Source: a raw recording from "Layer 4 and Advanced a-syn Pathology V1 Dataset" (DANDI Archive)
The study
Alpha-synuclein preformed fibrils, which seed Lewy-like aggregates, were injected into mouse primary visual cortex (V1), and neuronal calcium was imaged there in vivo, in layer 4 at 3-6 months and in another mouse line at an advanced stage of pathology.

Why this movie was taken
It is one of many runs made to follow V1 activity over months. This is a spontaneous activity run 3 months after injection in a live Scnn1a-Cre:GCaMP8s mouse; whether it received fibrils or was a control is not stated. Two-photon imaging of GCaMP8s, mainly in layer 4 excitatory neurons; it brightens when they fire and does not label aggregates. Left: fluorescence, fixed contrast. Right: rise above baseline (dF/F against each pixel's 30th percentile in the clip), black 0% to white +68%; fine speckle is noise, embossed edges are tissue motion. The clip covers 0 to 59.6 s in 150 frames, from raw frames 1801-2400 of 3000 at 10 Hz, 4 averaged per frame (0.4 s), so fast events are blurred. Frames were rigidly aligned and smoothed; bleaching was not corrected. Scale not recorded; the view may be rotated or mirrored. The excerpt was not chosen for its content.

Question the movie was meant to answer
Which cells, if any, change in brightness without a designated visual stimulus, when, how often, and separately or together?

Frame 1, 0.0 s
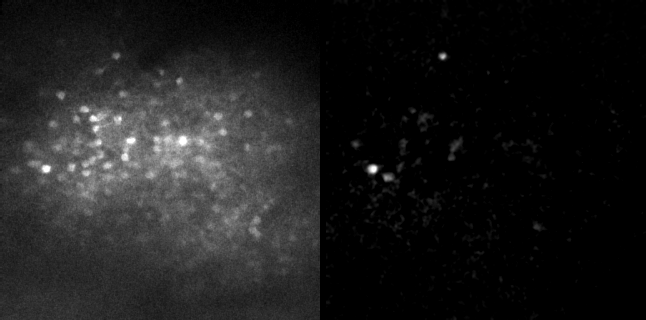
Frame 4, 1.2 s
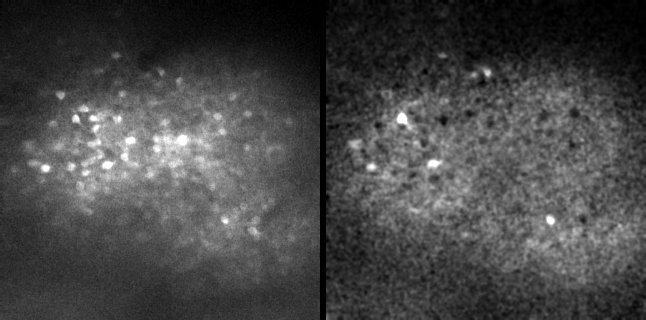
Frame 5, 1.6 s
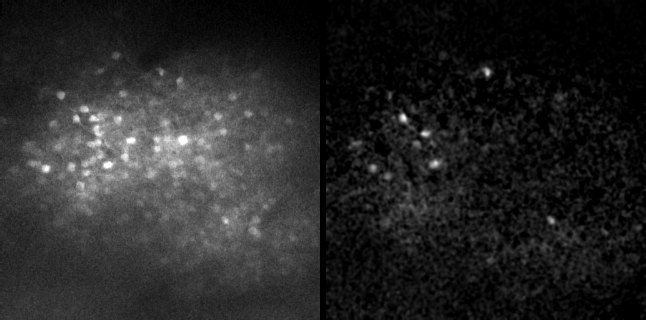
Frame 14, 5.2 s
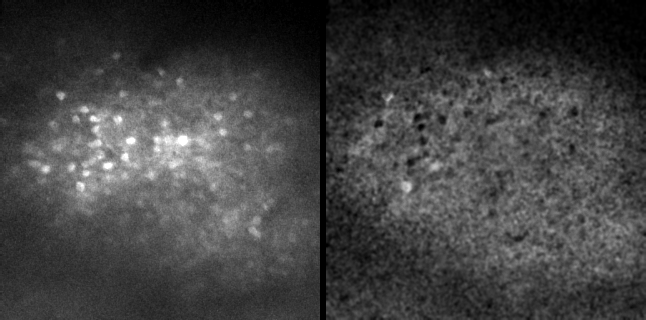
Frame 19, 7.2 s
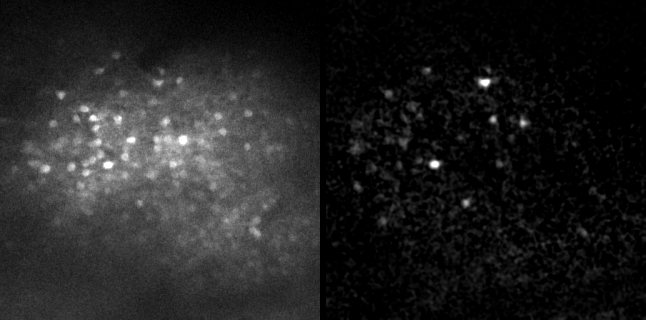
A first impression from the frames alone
Broad rises recur at roughly 5-6 s spacing, and weak rises may fill the late gap. Seen: the strong rises peak near 1.2, 6.4, 11.6, 17.6, 25.6, 31.6, 36.8, 40.8 and 57.2 s, so most early intervals are 4-6 s, with one of 8 s. Weaker rises at 46.0 and 51.2 s split the long late gap into intervals of about 5-6 s. Inference: a slow rhythm of arousal or thalamocortical excitability may continue while its amplitude changes, so weak and strong rises could be one process. Caution: only about ten cycles are available, other weak rises (22.0, 34.0, 48.8 s) do not fit neatly, and choosing which weak ones to count invites over-reading.

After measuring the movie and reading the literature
Brain haze brightens repeatedly; steady rhythm unproven
In a one-minute recording of mouse visual cortex, the background glow brightened eleven times at fairly even gaps of about 5.6 seconds, but four other spontaneous recordings lacked this evenness, and small tissue movements tended to occur with the brightenings, so a brain rhythm is not shown.

First, what could not be tested: whether arousal, thalamus or behaviour drives these rises. No behaviour trace is present, and only 600 of 3000 raw frames are available. Spectral tests for a 5-6 s rhythm came out negative.

The rises themselves are real. All nine strong ones are at the stated times, +25 to +36% in pixels between cell bodies, and both gap-fillers exist. They extend beyond the patch (r=0.93 with the margin). Their size varies many-fold over the field and the brightest cell bodies rise less in proportion, so stray light and laser gain are unlikely, though a fitted gain term also follows them. Shared neuropil calcium is inferred.

Is it a rhythm? Evidence is split. A fixed prominence rule finds 11 events, the nine strong plus 46.8 and 51.2 s, at 5.6 s mean and CV 0.19. Allowing for choice of threshold, red noise is this even in 1.4% of surrogates. But autocorrelation at 5.2 s (p=0.33) and band power (p=0.11) do not exceed red noise, and the largest spectral peak is near 7.4 s. Strong events alone are irregular (CV 0.53), and adding the reader's other weak peaks gives 0.31. These spectral tests find the grating movie's 4 s cycle but would miss many loose rhythms mixed with noise, so they cannot exclude one.

Repetition is the strongest point against it: even spacing appears in 0 of 4 other spontaneous clips, two from this mouse. Excess 5 s power appears in one of the four, mouse 1151. With five spontaneous clips tested, one at p=0.014 is only suggestive.

Movement complicates the reading. In this clip the haze rises with frame-to-frame tissue jumps (r 0.37-0.44, 0 of 121 circular shifts). A motionless simulation gave r=0.34 from estimator bias, but with jumps six times smaller; only 3 of 11 events have a jump in the top tenth. Movement or the behaviour behind it may contribute; it is unlikely to create +36% rises alone.

Whether weak and strong rises are one process cannot be settled. The gap-fillers' maps differ from the strong mean, but equally bright flank frames often do too.

Coherent, state-dependent neuropil fluctuation in V1 is described in PMC5519560, and spontaneous calcium activity in a band containing 5-6 s in PMC5648115. The record mentions no rhythm. What remains is near-even spacing of 11 events in one of five spontaneous clips. I judge irregular shared activity most likely (60%), a loose rhythm possible (20%).

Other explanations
1. Loose 5-6 s rhythm of excitability with changing amplitude, about 20%. For: 11 events, CV 0.19, corrected p=0.014; 893's 5 s power; limited test power. Against: no spectral or autocorrelation excess here, even spacing in 0 of 4 other spontaneous clips.
2. Movement artefact as sole cause, about 10%. For: jump correlation above; band-filtered (0.13-0.24 Hz) zero-lag r 0.59-0.68, embossed edges at 22.0 and 46.0 s. Against: rises reach +36% with sub-pixel displacement; sharpness is not lost at strong rises; individual cells brighten with them. 893's 5 s x-motion (p=0.001) is not phase-locked to its neuropil (p=0.48).
3. Laser gain change, about 3%: the brightest 1% of pixels have 0.45 of neuropil's relative slope. Against this exclusion: the fitted gain term tracks neuropil better than the offset (r 0.96 and 0.82) and the broad soma mask has about 0.86 of neuropil's relative slope; the patch-shaped haze can produce both.
4. Light leak, about 3%: p5-95 ranges differ from 1.6 to 79 raw units over the field.
5. Heartbeat aliasing at 10 Hz sampling or vessel change, about 4%: untestable in these averages.

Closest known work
Nearest: PMC5519560 (opened in passages): two-photon neuropil in mouse V1 layer 2/3; stimulus-independent modulation is coherent over at least 200 um, stronger than between cells, and state-dependent. Same: shared haze. Differs: layer 2/3, OGB/GCaMP6s, noise correlations during gratings; no 5-6 s period in passages read. Left as new: only the near-even spacing of 11 events in one layer 4 clip, which did not repeat.
PMC5648115 (opened in passages): wide-field Thy1-GCaMP6, awake and anaesthetised; spontaneous activity analysed at 0.08-0.4 Hz, which contains 5-6 s. Differs: wide-field, no layer 4, no 5-6 s rhythm in passages read.
PMC6331430 (opened in passages): review; cortical state and pupil fluctuate in quiet wakefulness. Differs: mainly electrophysiology, no such period in passages read.
PMC8643497 (opened in passages): fibril-seeded mice, S1 layer 2/3; more spontaneous activity and whisking-linked correlation. Differs: area, layer, neuropil subtracted.
PMC8152899, PMC10238096 (search openings only): LGN cells and cholinergic/noradrenergic axons track arousal.

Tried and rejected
Changed after rechecking: my first draft said that regularity came only from picking events, that weak rises look different from strong ones, and that motion was unrelated. The selection-corrected test, the brightness-matched maps and the jump test went against each, so these were withdrawn or weakened.
Not run: full 3000-frame analysis and interval comparison with pupil, whisking, running, breathing or screen timing; the clip holds 600 raw frames and no such traces.
Processing: averaging 4 frames (0.4 s) blurs events, quantises intervals and could alias breathing or heartbeat; a 60 s excerpt holds about 11 events, enough for chance regularity; rigid alignment removes slow shifts but leaves sub-pixel ones. dF/F scaling is not the cause, since rises were measured in the fluorescence panel.
Tried: AR(1) surrogates, phase comb, threshold scan, split segments, residual after removing outside signal (main period 6.8 s), two motion estimators, power simulations. Band-filtered jump coupling (largest |r| 0.79-0.83 at 2.4 s lag) was not leaned on: few cycles, wide lag search, and 745 gives |r| 0.55-0.61 with a different sign pattern. 'Focus' correlation (r=-0.63) was not read as defocus. Dozens of p values, mostly uncorrected.

